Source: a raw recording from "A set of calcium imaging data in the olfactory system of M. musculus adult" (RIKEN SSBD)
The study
In vivo two-photon GCaMP imaging at several levels of the mouse olfactory system, comparing activity during nasal airflow (natural breathing, artificial sniffing or continuous flow) and during odors at several dilutions.

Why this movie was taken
It is one recording of a series with benzaldehyde/ethyl hexanoate mixtures under periodic or continuous airflow, not chosen for what it shows. Here the odor is 'EHXbz' 1:10000 (name and dilution inferred from the file label, proportions unknown) with periodic airflow, one artificial sniff per 0.6 s (inferred). The signal is from mitral/tufted cells in the olfactory bulb, probably dendrites in glomeruli (inferred); GCaMP variant not recorded. Both panels show the same 509 x 24 µm strip, 0.66 µm per pixel. Top: gray fluorescence, lightly smoothed. Bottom: dF/F against the mean of 41-46 s, 4 µm blur: black no change, red +30%, yellow +80%, white +150% or more, blue -25%, cyan -50%. There are 188 frames, 0.106 s apart, each the mean of 3 scans, covering 41.0-60.8 s of a 315 s recording. Stimulus times are not recorded; onset of the first of six presentations is inferred at about 48 s. No motion or bleaching correction; detector offset not subtracted.

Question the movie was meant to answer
Does fluorescence change along the strip around the inferred odor time or with the sniff cycle, and if so where, when and in which direction?

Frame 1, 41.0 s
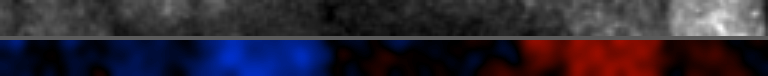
Mitral and tufted cells are the output neurons of the olfactory bulb. Each usually sends one apical dendrite into a single glomerulus, where its tuft receives glutamate from sensory axons that all express the same odorant receptor. Periglomerular and short-axon cells shape that input and can suppress it. GCaMP in the tufts reports calcium entering with synaptic drive and spikes, smoothed by the sensor's kinetics. In other work, airflow alone drives some glomeruli, because sensory neurons respond to mechanical force as well as to odor. The experiment asks how an ethyl hexanoate/benzaldehyde mixture adds to, or disrupts, activity paced by the 0.6 s artificial sniff.

At this moment, about 7 s before the inferred odor onset, the tufts are already unequal. A domain about 80 µm wide, next to the brightest segment at the strip's end, sits roughly 15% above its own baseline mean, while another stretch of about 80 µm nearer the other end sits about 15% below. These widths fit single mouse glomeruli, whose median effective diameter is about 78 µm [PMC12686850], so the cells within each probably share input. The brightest segment is near its mean; its high resting fluorescence may reflect more sensor or dendrite rather than more activity. Opposite deviations could mean different sniff phases, slow spontaneous fluctuation or tissue motion, and one frame cannot separate these.

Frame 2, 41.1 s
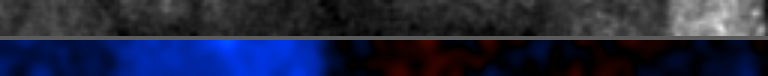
The raised tufts beside the brightest segment lose calcium signal quickly: their domain falls from about 15% above its mean to near baseline in 0.1 s, so the elevation was brief rather than a slow drift. A fall this fast is steep for many GCaMP variants, but it could be the tail of an airflow-evoked transient as the sensory axons' glutamate release subsides. Toward the other end, the tufts already low sink further, to about 20% below their mean, and roughly 50-60 µm of neighbouring neuropil now joins them at about 15% below. The low zone is therefore about 140 µm wide and probably spans more than one glomerulus.

Its inner edge and the edge of the brightest segment hold position, which argues against sideways tissue movement but not movement in depth. The low phase may be the trough between sniff-driven transients or periglomerular inhibition. Recovery within the 0.6 s cycle would favour sniff pacing.

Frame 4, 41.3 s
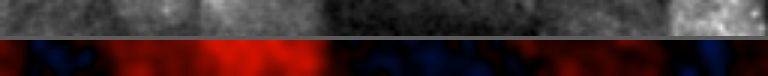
The low tufts now fire up together: a domain about 80 µm wide swings from roughly 20% below its mean to about 15% above within 0.1 s, then reaches nearly 25%. The tufts in the adjoining 60 µm climb more evenly, returning to near baseline first and ending only 10-15% above it. The sharp, fixed border between them, and their different time courses, support two neighbouring glomeruli with different receptor input rather than one. The domain beside the brightest segment also begins to rise, weakly, while the brightest segment stays near its mean.

Sensory axons probably release glutamate as an artificial sniff moves air through the nose, and calcium enters the tufts. Recovery within 0.6 s fits sniff pacing, though one upswing cannot prove it. Because the reference averages over several cycles, the earlier low phase may be simply a trough, with no need for inhibition. Such domain-specific timing makes whole-field movement in depth less likely.

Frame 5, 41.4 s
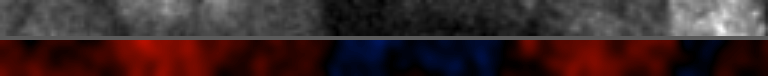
The tufts in the 80 µm domain lose most of their calcium signal just as their neighbours gain: they drop from nearly 25% above their mean to about 5% in one frame, while the adjoining 60 µm domain climbs from just over 10% to about 16%. The domain beside the brightest segment also rises, to just over 10%. This staggered order supports separate glomeruli with different timing, perhaps because their sensory axons respond at different phases of airflow, or because local inhibition cuts one response short.

The collapse needs a fast GCaMP variant if it is only calcium clearing, so part of it may be tissue moving in depth with breathing or heartbeat. A tilted or uneven shift could affect glomeruli differently even though their side borders stay put. The dim middle stretch dips only about 3% below its mean, too little to interpret from one frame.

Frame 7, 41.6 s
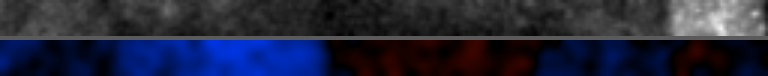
The tufts in both adjoining domains fall back into a trough, and the 80 µm domain leads its neighbour down. Its tufts pass from about 5% above their mean to roughly 10% below while the 60 µm neighbour only reaches baseline; one frame later they sit near 20% and 12% below. The lead seen on the rise persists on the fall, which favours two glomeruli with different sniff phases, probably set by how their sensory axons follow airflow.

This trough comes about 0.6 s after the last, in the same 140 µm, as sniff pacing predicts, though it is only one repeat. The domain beside the brightest segment joins the cycle late and unevenly: its tufts peaked just over 10% high at 41.4 s, after the leader, and are now about 4% low, where they were about 15% high near the start. Their input probably follows the same rhythm with a strength that varies from sniff to sniff.

The brightest segment stays near its mean, against a uniform depth shift, but uneven breathing movement remains possible. The dim middle's rise of about 3% comes as the adjoining domains dip, as it did in the last trough, but it is too small to interpret yet.

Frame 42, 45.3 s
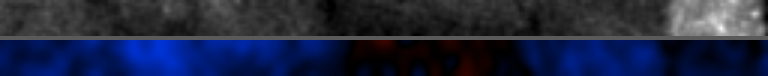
The tufts keep the same rhythm about 3.7 s later, still before the inferred odor, so airflow alone probably drives it. In the latest cycle the 80 µm domain jumps from about 20% below its mean to nearly 20% above in one frame, then falls back within 0.4 s. Its 60 µm neighbour follows by somewhat less than one frame, as before. Now the neighbour is still near its trough, about 17% low, while the leading tufts have begun to recover.

The tufts beside the brightest segment also cycle, peaking late with the neighbour or just after it, at about 10% in this cycle and nearly 20% at 42.6 s. The dim middle again runs weakly opposite, 2-3% high in the trough and low at the peak, so its change is more than noise: perhaps local inhibition, a late sniff phase of its own, or movement in depth.

A stable order across cycles fits fixed sniff phases in different glomeruli and weakens irregular movement as the cause, though movement locked to breathing or airflow could also recur.

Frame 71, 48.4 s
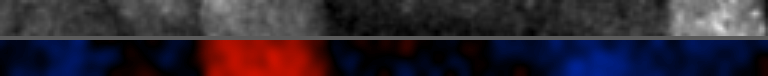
The tufts still follow the airflow rhythm, with no clear odor response about 0.4 s after the inferred onset. The 80 µm domain has just jumped from nearly 20% below its mean to about 20% above in one frame, as it did before the odor, and its peak one cycle earlier was similar. The 60 µm neighbour again peaked one frame later, at about 13%, and the tufts beside the brightest segment peaked with it. Amplitude and order are therefore unchanged, so this upswing is probably another airflow-driven input rather than the odor.

The tufts beside the brightest segment gave one unusually large cycle at 47.4-47.5 s, about 27% above their mean, before any likely odor; their sniff-to-sniff drive is variable, so a single big peak there would be weak evidence of odor.

The odor may not yet have reached the epithelium, or the true onset may be later. The brightest segment is not flat: it swings about 5% either way and peaks last, roughly 0.1 s after the neighbour. A real late phase in a weakly driven glomerulus would explain this, as would slight breathing-locked movement in depth.

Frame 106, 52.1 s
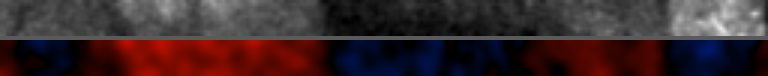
The odor has now come and gone, and it excited some glomeruli while silencing another. The far-end tufts and those in the brightest segment respond first: the brightest segment starts climbing at 48.8-49.0 s, and by 49.2 s it is about 55% above its mean and the far end, nearly flat before, almost 90%. Both fall back and rise again about 0.6 s later, to roughly 35% and 45%, so the mixture drives about two pulses of receptor input, paced by sniffs or by odor delivery. The dim middle, about 120 µm wide, is recruited later: it reaches about 25% at 49.5 and again at 50.0-50.1 s, each time as the early responders fade. It therefore contains responsive tufts with a late phase, probably set by slower or weaker input, or by release from early inhibition.

The 60 µm neighbour does the opposite. It misses two airflow peaks and stays about 12-26% below its mean from 48.8 to 50.1 s, then returns to its usual peak at 50.3 s, while the adjoining 80 µm leader keeps jumping to about 20%. Such selective loss argues against a depth shift and for inhibition by periglomerular or short-axon cells, though the odor could also reduce that glomerulus's sensory input. In other work, odors excite some mitral/tufted glomeruli and suppress others in the same field [PMC11908152].

The tufts beside the brightest segment reach about 23% at 49.3 s, within their earlier range, then barely rise on the next sniff. The brightest segment undershoots to about 10% low near 50.7 s and is still slightly low now, perhaps after-inhibition or slow recovery. By 52.1 s the airflow rhythm is back in every domain it paced before.

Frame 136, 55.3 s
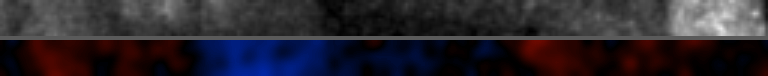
The tufts are locked to the airflow rhythm again, with no further odor response in this interval. The 80 µm domain leads, rising from about 20% below its mean to 20% above over two frames in the latest cycle, and its 60 µm neighbour, fully recovered from its suppression, peaks one frame later at about 14%. The slower-looking rise probably reflects where the frames fall within the 0.6 s sniff.

The far-end tufts, so strongly driven by the odor, are back to a faint airflow rhythm: they peak late, only about 5% high, while the leading tufts have already dropped 10% below their mean. Glomeruli with graded sniff phases would explain this order; strong odor drive and weak airflow drive can therefore coexist in one glomerulus.

The tufts beside the brightest segment vary most, peaking at about 5% near 52.8 s, over 20% at 54.7 s and about 11% at 55.2 s. The brightest segment, depressed after its odor response, averages only about 2% below its mean over each cycle and comes back to the mean late in the sniff, so the undershoot is fading rather than lasting as bleaching would.

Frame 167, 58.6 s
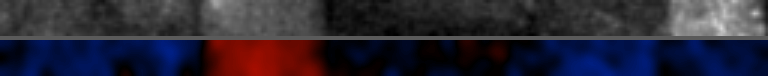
The tufts remain paced by airflow about 8 s after the odor response ended, and the strongest glomerulus has not weakened. The 80 µm domain still reaches more than 20% above its mean, sinks to just over 20% below, then returns to about 15% above in one frame. Its 60 µm neighbour again follows one frame later, still about 7% low now, with peaks and troughs as large as before the odor. Such a stable order fits fixed input timing, and its survival shows that the odor's suppression left no lasting mark on that glomerulus.

The weaker domains fluctuate more. The tufts beside the brightest segment peak at about 12-15% until 57.0 s, then only 3-6% in the next two cycles, and the far-end tufts fade with them, from about 6% at their peaks to no rise above the mean. A shared dip in sensory drive, local inhibition or a small depth shift could do this. Bleaching is unlikely, because the brightest segment and the leader hold their level. The dim middle again runs weakly opposite to the neighbour, as it did before the odor.

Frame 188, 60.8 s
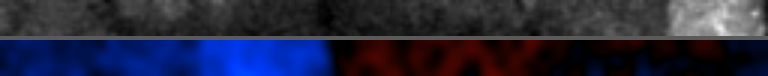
The tufts end the clip still paced by airflow, more than 10 s after the odor response. The 80 µm domain jumps from about 20% below its mean to about 15% above, holds for about two frames, then sinks back to about 20% below. Its neighbour follows and is now only about 12% low.

The tufts beside the brightest segment recover from their weak cycles, peaking at 16-22%, within the range they showed before the odor. They peak as the leading domain is already falling, which fits separate input timing and argues against a uniform depth shift. The far-end tufts regain a late peak of nearly 10% at 60.1 s, barely pass their mean in the next cycle and are about 9% low now; they follow the sniff weakly, on top of slower fluctuations.

Variable sensory drive or local inhibition could explain both, though uneven airflow-locked movement remains possible. No domain repeats the large, opposite-going changes seen during the odor, so these last cycles show the bulb back at its airflow-paced baseline.

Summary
Mitral and tufted cells collect glutamate from sensory axons in glomeruli, where local interneurons shape the input, and GCaMP reports the calcium that follows. Airflow paces these tufts throughout: the 80 µm domain completes about 33 cycles in 19.8 s, a period of 0.60 s, swinging from about 20% below its mean to 20-25% above. The others follow in a stable order: the 60 µm neighbour about 0.07 s later, the tufts beside the brightest segment (variable, 2-27%) and the far end about 0.12-0.15 s later, and the brightest segment, only about 4%, last.

From about 48.8 to 50.3 s the odor breaks this pattern. The far end and brightest segment rise to almost 90% and 55% at 49.2 s and again, less, near 49.8 s. The dim middle follows about 0.3 s later, reaching 25% twice. The 60 µm neighbour loses two peaks and falls to 26% below its mean, while the leader keeps cycling. A faint late response lingers in the dim middle, the brightest segment undershoots by about 10%, and the airflow rhythm then continues to 60.8 s.

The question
Yes to both parts. Fluorescence follows the sniff cycle, rising and falling around the mean, strongest in the 140 µm of the leader and its neighbour, weaker beside the brightest segment, and faint elsewhere. It also changes with the odor, beginning about 0.8-1 s after the inferred onset: up at the far end, in the brightest segment and, late, in the dim middle; down in the neighbour; little in the leader and the domain beside the brightest segment.

In two companion recordings of apparently the same strip under continuous airflow, the 0.6 s rhythm is gone, but early excitation at both ends and the neighbour's dip return at the same time. The rhythm therefore needs periodic airflow, and the odor response does not. Tissue held position sideways to a fraction of a micrometre in the textured brightest segment; depth was not recorded, so movement driven by each air pulse is not excluded as part of the rhythm. It cannot easily explain an odor response that excites some glomeruli and suppresses one.

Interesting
1. The neighbour is suppressed while the leader beside it is spared. Inhibition by periglomerular or short-axon cells is likely; short-axon cells release GABA and dopamine across glomeruli [PMC7304284]. The companions dip there too, by about 12-13% with no sniff rhythm to lose, so missing airflow drive alone is not enough. The odor might instead reduce tonic sensory input. I am sure of the suppression, moderately of inhibition. Imaging sensory axons, and blocking GABA receptors locally, would separate these.

2. The dim middle's two odor peaks come at the same sniff phase as its faint baseline rhythm, 2-3% and opposite to the neighbour. It may hold late-phase glomeruli that airflow barely drives and odor drives well, rather than a passive surround. At about 120 µm it is wider than a typical glomerulus. Confidence is moderate. Imaging it at several depths, with single cells labelled, would test this.

3. The double odor peak is 0.6 s apart here, but also under continuous airflow, so it may come from pulsed odor delivery as much as from sniffing. Recording odor at the nostril would decide.

4. The leader's signal has a half-decay near 0.18 s in the average cycle, which fast GCaMP variants can follow, so movement is not needed to explain the fall. With 5.7 frames per cycle, peak heights partly reflect sampling, and single-cycle differences deserve caution.

